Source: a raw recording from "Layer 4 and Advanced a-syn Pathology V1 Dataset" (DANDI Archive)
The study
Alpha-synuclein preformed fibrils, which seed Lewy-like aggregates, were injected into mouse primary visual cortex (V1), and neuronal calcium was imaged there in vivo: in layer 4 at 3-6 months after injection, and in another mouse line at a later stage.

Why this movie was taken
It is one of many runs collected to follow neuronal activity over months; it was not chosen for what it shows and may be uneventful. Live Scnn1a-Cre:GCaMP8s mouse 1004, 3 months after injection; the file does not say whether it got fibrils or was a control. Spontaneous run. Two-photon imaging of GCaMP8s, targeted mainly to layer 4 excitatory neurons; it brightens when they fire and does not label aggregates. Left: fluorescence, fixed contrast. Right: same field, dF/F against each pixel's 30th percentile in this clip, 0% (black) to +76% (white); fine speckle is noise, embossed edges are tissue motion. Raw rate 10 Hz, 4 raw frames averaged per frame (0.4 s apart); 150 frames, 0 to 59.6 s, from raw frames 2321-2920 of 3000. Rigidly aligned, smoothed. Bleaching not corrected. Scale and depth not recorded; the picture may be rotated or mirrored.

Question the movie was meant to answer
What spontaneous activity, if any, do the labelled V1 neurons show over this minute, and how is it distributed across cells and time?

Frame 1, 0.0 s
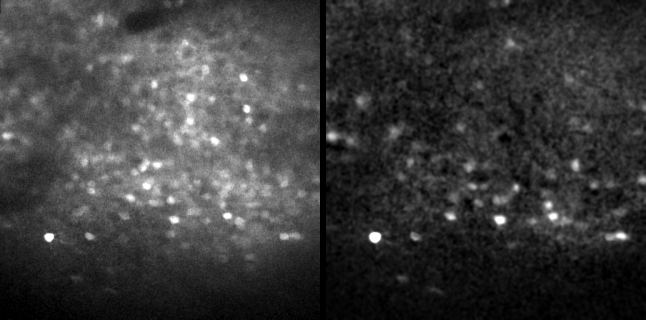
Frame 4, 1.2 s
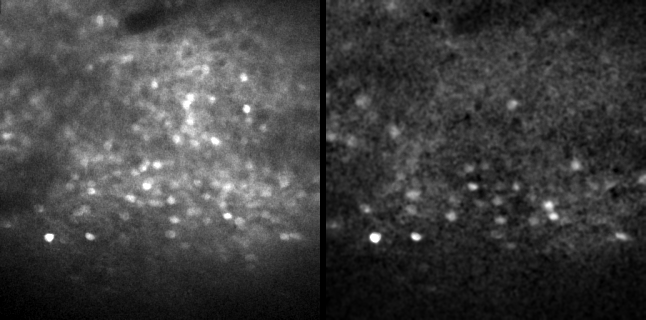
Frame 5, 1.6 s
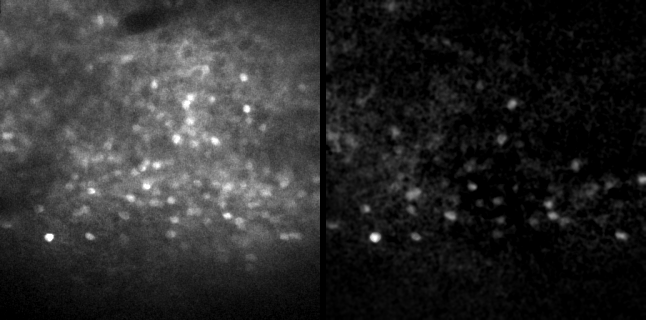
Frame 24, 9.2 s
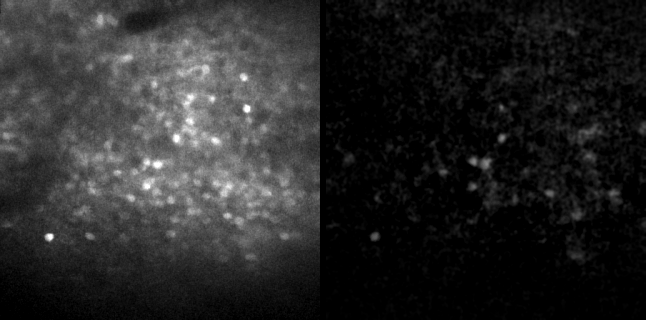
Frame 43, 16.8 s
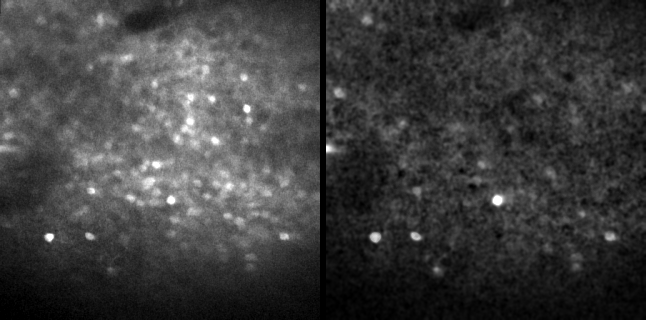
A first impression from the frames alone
The early 'brightest cell', the 16.8 s 'peripheral soma' and the 38.8 s 'isolated neuron' are one repeatedly bursting neuron. Seen in frames: the same site is saturated at 0 s, strong again at 4.8-6.8 s, bright at 11.6-17.2 s, almost absent as a filled disc from about 20 to 37 s, saturated at 38.8-40.8 s and again at 59.6 s. The notes treat these as separate cells. Joined up, they give one neuron with clustered bouts, a pause of about 20 s, and then renewed bursts. Inference: a neuron with slow switching between active and silent modes, or one with unusually strong expression or altered calcium handling. Its high resting fluorescence makes both worth checking.

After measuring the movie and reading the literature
One bright neuron flares repeatedly through the minute
The bright spot at the lower left is one nerve cell that flares about five to ten times in a minute, depending on the cut-off, and its active and quiet spells are no longer than those of many other cells in the same film.

Tests that failed or could not be run come first. The cause of this cell's activity is untested: there is no electrical recording, behaviour, treatment identity, aggregate label or depth stack, and only 60 of 300 s is available. The cell could not be found in the mouse's other two movies. My own suggestion that it follows shared cortical state did not survive control: correlation with distant cells falls from 0.458 to 0.166 after removing whole-frame brightness and to 0.039 after also removing neuropil.

What is seen is one neuron. In nine of nine active and quiet epochs its outline keeps the same centre to within about 0.6 px. Its rim, used because the soma saturates, rises repeatedly, with an abrupt increase at 38.4 s. A fine process appears to brighten with it, weakly supported by measurement. In-plane movement is at most half a pixel. Image sharpness is slightly lower when the cell is bright, so ordinary loss of focus does not explain its quiet spells, although axial movement was not measured.

The reader's timing depends on the cut-off. With 50-60% of the range, the pause is 20.8-24.8 s, as described. With 20-40%, a weaker event near 32 s divides it and the longest pause is 12-14 s. The soma never vanishes: it remains a filled bright disc in the raw panel, and its disappearance is a product of the dF/F baseline.

The pattern is not exceptional here. Over those thresholds, 36-63% of 138 ROIs have pauses at least as long, and 22-51% have bouts at least as long. It does rank first in contrast and fourth in active fraction, but its surround is about half as bright as the main band. Long bouts and pauses appear in some cells of all five other movies. This count cannot establish switching: 10-20% of phase-randomised traces also pass, against 29% of real ones. The excess may reflect structured bouts and counts mildly against a purely random account.

The best explanation is an active neuron in a dim surround (about 75%). Strong indicator expression may contribute; three of three other bright somata are also centre-filled, so nuclear filling is unresolved. Intrinsic switching or altered calcium handling has no direct support.

The nearest opened paper describes intermittent spontaneous activity of visual cortical neurons (PMC8376248). Fibril work reports raised group activity without disturbed kinetics (PMC8643497). The record has no cell-level result and no source paper was found. This cell adds only another example.

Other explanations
1. Strong expression or nuclear filling raising resting brightness: about 35% as a contributor. For: highest quiet centre/background ratio, 4.6. Against or undecided: 3 of 3 other bright somata also peak at the centre; nucleus and cytoplasm are not separable here. 
2. Intrinsic active/silent switching: about 5%. Needed test: a two-level (bimodal) distribution over many switches with unclipped data; not possible with 5-10 bouts in a clipped minute. Against: intermediate levels, and phase-randomised traces give 10-20% of ROIs with long bouts and pauses, versus 29% real, so the criterion does not show switching. That excess of 9-19 points is compatible with non-random bouts and is reported against me.
3. Altered calcium handling or fibril effect: about 3%. Needed: treatment identity, aggregates, isolated transients; none available. Decay rank 55 of 138, and fall of 0.29 of range in 0.8 s lies within 0.23-0.49; the latter is at the slow side and distorted by clipping. 
4. Inhibitory or other cell type: about 10%; untested, one channel. 
5. Axial focus or motion: about 3%; in-plane checks are against it, and sharpness goes the opposite way, but no z-stack. 
6. Different cells at one site: about 2%; fixed centroid in 9 of 9 epochs.

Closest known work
Nearest opened: PMC8376248 (passages): intermittent spontaneous activity of single neurons in mouse visual cortex. Same: awake two-photon calcium imaging, individually varying activity. Differs: layer 2/3, GCaMP6, no fibrils. Nothing new remains beyond one more example, in a layer-4-targeted line.
PMC8643497 (passages opened): fibril mice show more spontaneous activity and synchrony but no disturbed transient kinetics; S1 layer 2/3, nine months, group statistics.
PMC9699699 (passages opened): nucleus-filled GCaMP neurons, which respond less; viral GCaMP6m in S1.
PMC5604087 (passages opened): brief, widespread epileptiform events in some GCaMP6 lines, 0/7 for Scnn1a;Camk2a-tTA;Ai93; not this pattern.
PMC4908144 (opening only): slow bursting layer 6b neurons in slices; different layer and preparation.
PMC5030095 (opening only): state modulation in V1; coupling not shown here.

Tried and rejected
Shared-state explanation: failed partial-correlation controls. Single-threshold pause claim: replaced by a threshold range. The 10-s bout-and-pause count: background points passed 1 of 221, but mostly because they fail the signal-to-noise gate; phase-randomised traces are the better control and pass at 10-20%. Core trace: clipped; rim trace includes blur and some clipping. Finding the cell in other runs: control 0.95; other 3-month run 0.104, no better than flipped; 5-month run 0.278 versus flipped 0.151 but different cells. Centre-to-shell ratio: 1.2, not diagnostic. Decay fits 0.8-2.5 s include ongoing firing and are not indicator kinetics.
Processing: averaging 4 frames (0.4 s) hides single spikes and sub-second structure; the 60-s excerpt of a 300-s run cuts the first and last bouts and prevents pause statistics; clipping flattens peaks. The 30th-percentile baseline creates the apparent disappearance in dF/F. None creates the raw-panel rises, which are local to the soma and present in the less clipped rim. No depth projection was stated.

